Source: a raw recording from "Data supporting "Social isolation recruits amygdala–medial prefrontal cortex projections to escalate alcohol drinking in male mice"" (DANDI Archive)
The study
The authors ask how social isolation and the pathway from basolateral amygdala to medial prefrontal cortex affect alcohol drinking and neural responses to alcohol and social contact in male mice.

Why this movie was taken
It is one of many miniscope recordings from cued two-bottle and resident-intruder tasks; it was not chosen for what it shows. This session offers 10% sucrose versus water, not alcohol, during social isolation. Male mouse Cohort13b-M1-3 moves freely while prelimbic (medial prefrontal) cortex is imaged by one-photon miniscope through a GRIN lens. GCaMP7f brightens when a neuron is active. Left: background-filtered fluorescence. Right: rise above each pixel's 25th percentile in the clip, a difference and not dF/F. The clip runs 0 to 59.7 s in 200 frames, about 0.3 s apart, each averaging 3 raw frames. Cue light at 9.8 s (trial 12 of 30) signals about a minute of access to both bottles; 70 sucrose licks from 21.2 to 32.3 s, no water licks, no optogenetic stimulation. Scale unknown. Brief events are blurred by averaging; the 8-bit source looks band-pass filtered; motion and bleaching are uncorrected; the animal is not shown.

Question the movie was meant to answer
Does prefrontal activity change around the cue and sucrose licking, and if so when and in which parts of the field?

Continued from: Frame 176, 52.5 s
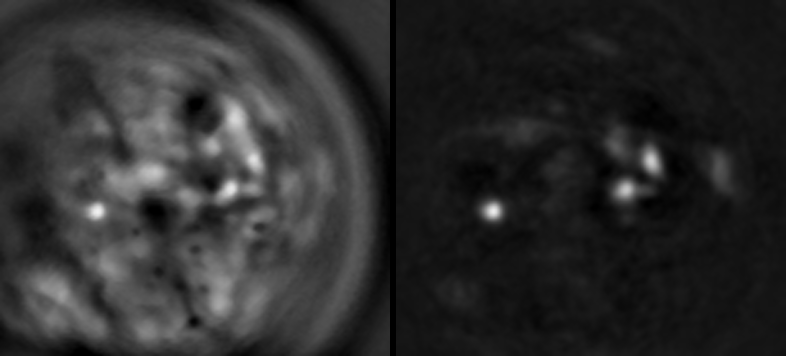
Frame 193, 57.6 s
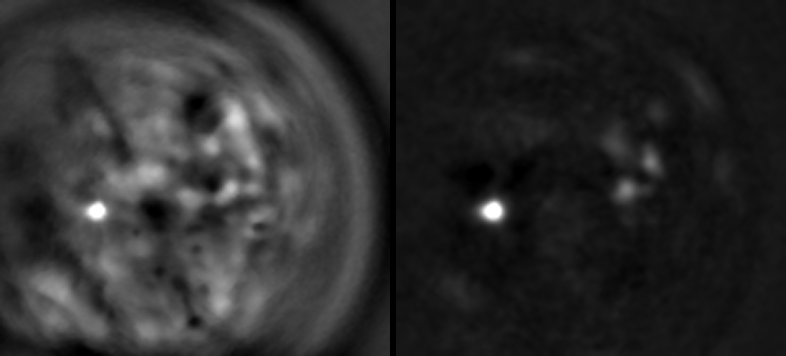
One prelimbic neuron fires a new strong burst about 24 to 25 s after the last lick, while the rest of the active set winds down. The neuron just below the far cell fades steadily until about 55.8 s, then rebrightens by 56.7 s and dominates the field by 57.6 s. Calcium was evidently being cleared before a fresh, intense run of spikes raised it again. It also burst at about 41, 45 and 47 s, and at 13 s after the cue, but not during the licking bout, so it fires in repeated bouts outside drinking, with no visible recruitment of its immediate neighbours. The dark areas beside it deepen as it peaks, probably from filtering rather than inhibition.

The neuron beyond the streak's lower end, the soma-sized neuron, the early burst cell beside it and the source near the lens edge fade or hold throughout, so this is not a shared rise. The diffuse site beside the vessel dims, then recovers slightly by about 57 s without the earlier dark patch outside the streak, so displacement alone is a weaker explanation for it. A faint edge arc also appears, its origin still uncertain.

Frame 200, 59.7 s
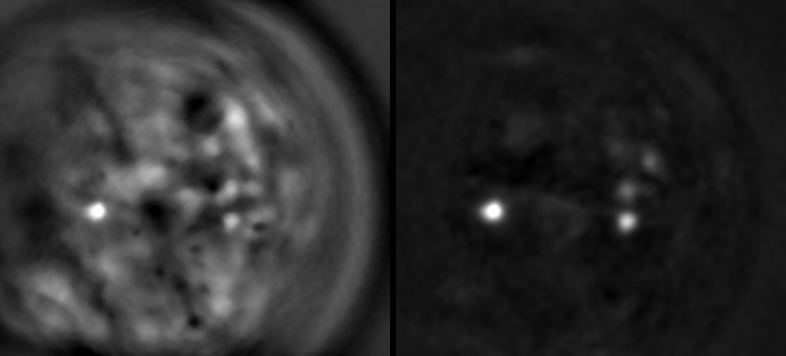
One prelimbic neuron switches on again about 26 s after the last lick, while its neighbours wind down. A compact source directly below the soma-sized neuron is faint at 58.2 s, clear by 58.8 s and still brightening slightly at 59.7 s, as repeated spikes would produce. It lies exactly where the compact neuron below the streak fired at 40.2 s, so this is that cell's second bout. The soma-sized neuron above fades meanwhile, so the two are separate cells. The cell between the streak and the early leader, strong after the cue, also rises weakly, with a peak near 57.9 s.

The neuron just below the far cell stays bright but loses about a fifth from 57.6 s, judged from its unsaturated rim. The neuron at the streak's lower end and the site beside the vessel dim.

The dark areas beside the bursting cell largely lift by 58.2 s and partly return while it stays bright, so its filter shadow alone does not fit; slight tissue movement may contribute.

Across the minute, cells mostly take turns and several return at the same sites. More sites are active around the cue and just after licking than during most of the bout, with no field-wide response to either event. One trial cannot establish tuning.

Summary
Prelimbic pyramidal neurons, restrained by local interneurons, are known from other work to combine value and context signals that guide reward seeking. GCaMP7f reports their recent spiking. In this movie a few neurons are active at a time, the active set keeps turning over, and several cells return. Before the cue, one cell bursts at 1.2 to 2.1 s and another climbs for over 3 s until about 7.8 s. More sites start from about 8.4 s, and after the cue at 9.8 s the cell beside the early leader climbs to 12.9 s and another bursts at 13.2 s. A pair near the vessel brightens at 20.7 s, just before licking, and a lower-field site, active twice before, by 22.2 s. The field then thins to two or three clear sites for most of the bout. Several regions rise together from about 31.5 to 33.0 s, as licking ends, and fade over about 4 s. Turnover resumes without licking, with strong bursts at 45.9 and 57.6 s. Nearly every cell fades slowly, mostly with time constants of 3 to 9 s, so slow calcium clearance explains the decays as well as tapering spikes.

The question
The movie answers this partly. Prefrontal activity changes around both events, but locally, and no field-wide response follows the cue or the first lick. Clearly active sites go from three at 9.0 s to eight at 12.0 s, spread over the streak, the lens edge, the lower field and the opposite side, but the rise starts before the cue. Near lick onset, activity changes beside the vessel (20.7 s) and in the lower field (22.2 to 22.8 s). From about 24 to 31.5 s, during licking, the field is among its quietest. The grouping at bout end spans the far cell, central cells, streak and lower-field patches, and begins up to 0.8 s before the last lick. Whether cue or sucrose caused any of these is not answered: similar bursts occur before the cue and without licking (2.1, 45.9, 57.6 s), small tissue shifts occur around 10.8 and 17.7 s, behaviour is unseen and this is one trial. A clip of the same mouse before isolation has equally quiet spells with almost no licking, and in another mouse activity rises during a lick bout.

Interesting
1. The neuron just below the far cell bursts at about 13, 41, 45 to 47 and 57 s: once after the cue and before licking, repeatedly afterwards, and not during the bout. It could favour non-licking states, or simply burst intermittently. The bursts are fairly certain, but their meaning is not. Aligning its motion-corrected trace to video across all 30 trials, with shuffled controls, would test this.

2. Sites start together around the cue, near bout end and, more weakly, at 44.4 s without licking. Shared input or a change in movement could drive these, but in a simple count of onsets no cluster exceeds what randomly timed onsets would give. Cell extraction with neuropil correction, plus accelerometry, could test synchrony beyond chance.

3. The same sites return after long silences: the small cell near the vessel (0 and 15 s), the early burst cell (2 and 48.6 s) and the compact cell below the streak (40.2 and 58.8 s). A recurring ensemble or independent intermittent firing could explain this. The matching positions are fairly certain. Neighbours briefly take opposite courses at 29.4 to 32.4 s and 41.4 to 42.6 s, but both pairs correlate positively over the minute, so local inhibition is not supported. Tracking these cells across trials would test whether they recur in a fixed order.

